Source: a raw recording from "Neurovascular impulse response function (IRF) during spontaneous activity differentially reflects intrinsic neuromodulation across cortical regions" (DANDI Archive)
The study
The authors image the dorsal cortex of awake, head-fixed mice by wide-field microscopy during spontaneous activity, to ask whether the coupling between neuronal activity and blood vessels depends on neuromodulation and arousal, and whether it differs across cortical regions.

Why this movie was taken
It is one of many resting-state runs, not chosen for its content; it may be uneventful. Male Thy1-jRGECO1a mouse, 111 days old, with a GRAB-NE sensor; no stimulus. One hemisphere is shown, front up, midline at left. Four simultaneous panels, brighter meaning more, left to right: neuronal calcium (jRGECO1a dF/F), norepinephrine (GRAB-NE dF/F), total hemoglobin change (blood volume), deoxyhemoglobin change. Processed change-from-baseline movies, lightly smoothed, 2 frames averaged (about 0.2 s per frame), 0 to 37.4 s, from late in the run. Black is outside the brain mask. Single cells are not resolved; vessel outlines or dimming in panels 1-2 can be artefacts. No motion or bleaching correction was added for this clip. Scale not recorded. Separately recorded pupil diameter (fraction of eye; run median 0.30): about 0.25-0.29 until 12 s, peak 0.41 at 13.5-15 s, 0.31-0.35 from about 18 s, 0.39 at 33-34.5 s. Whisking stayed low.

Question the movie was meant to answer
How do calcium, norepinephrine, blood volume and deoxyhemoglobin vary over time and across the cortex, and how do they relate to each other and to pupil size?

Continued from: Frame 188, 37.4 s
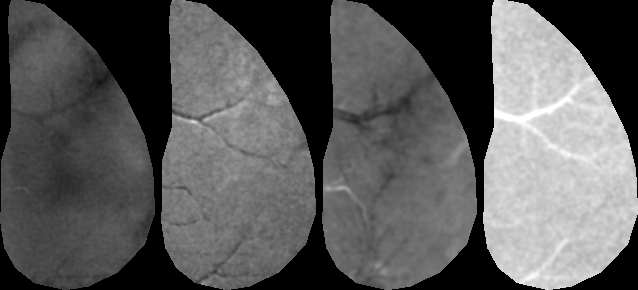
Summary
The cortex matches blood supply to neuronal activity through arterial dilation, while arousal acts on both neurons and vessels. The mouse began with a small pupil, low calcium and low blood volume (0.0 s). Before 12 s, local calcium bursts and blood volume were loosely related: volume recovered before the 3.4 s bout began and fell despite a strong burst at 5.0 to 7.0 s. Near-global activation at 12.0 s, as the pupil widened, was followed by dilation of probable pial arteries at 12.4 to 13.2 s. A second broad calcium wave at 13.8 s added no further dilation, and volume sank to a trough at 16.0 s while GRAB-NE was high. From 18 to 31 s, volume and deoxyhemoglobin cycled roughly every 3 s without matching pupil peaks, in arteries and tissue together. A second activation, strongest in central cortex at 32.8 s, preceded fullest dilation at 34.2 to 34.8 s. Arteries then relaxed, and the clip ended low in volume and high in deoxyhemoglobin, most of all in the draining veins (37.4 s).

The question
The movie answers partly. Calcium relates most clearly to blood around the two pupil peaks: broad activation came first, arteries gained volume within about 0.4 to 2 s, and deoxyhemoglobin fell (12.0 to 13.2 s; 32.4 to 34.8 s). Between them the hemisphere-wide signals were poorly ordered, but regions more active than average still tended to gain volume 0.4 to 1.2 s later. A local part and a pupil-linked global part have been described before in mouse visual cortex [PMC4922613]. Volume and deoxyhemoglobin usually moved oppositely, deoxyhemoglobin about 0.4 s behind, but both fell together at 24.4 s. Veins swung about 1.6 times as far as tissue with almost no lag, except after the second dilation, when they trailed by about 0.25 s. Across cortex, calcium and arterial volume varied regionally; deoxyhemoglobin was more uniform outside veins.

GRAB-NE mirrored volume throughout, suggesting residual blood absorption, which can rival real signals from such sensors [PMC12119086]. Yet at equal volume it was about 1% higher from 12 to 17.4 s than before, fading by about 21 s. With the volume-linked part removed it followed pupil size (correlation 0.71, against 0.14 without removal), and a second recording of this mouse agreed (0.74). Norepinephrine therefore probably rose with the first arousal; for the second, only brief excesses at 31.2 s and near 33 s suggest it. Two arousals cannot establish a rule.

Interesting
1. Central-medial cortex changes most: it is among the quietest areas at 0.0, 26.0 and 37.2 s but the most active at 33.0 s. Its neurons may be strongly state-dependent. I am fairly sure of the pattern here, unsure of the cause. Map areas with sensory stimulation and average many arousals, with whisking and body movement recorded.

2. The two arousals dilated arteries very differently: tissue volume peaked near 1 micromolar in the first and 3.5 in the second, although mean calcium peaked at a similar 4 to 5%. Volume-matched GRAB-NE was clearly raised only around the first, and the second calcium wave at 13.8 s brought no further dilation. Norepinephrine may restrain dilation, or central recruitment and starting state may set it. Confidence is good for the difference, low for the cause. Compare many arousals sorted by norepinephrine, and block adrenergic receptors locally.

3. Sudden 0.2 s volume losses in the large vein repeatedly coincide with broad calcium rises (12.0, 15.6, 23.2, 24.2, 32.6 s). Small body movements, which drive much spontaneous neural and vascular activity in awake mice [PMC8802326], may activate cortex and at the same moment shift the brain or squeeze the vein. Confidence is moderate for the coincidence, low for the cause. Record body movement and track brain motion.

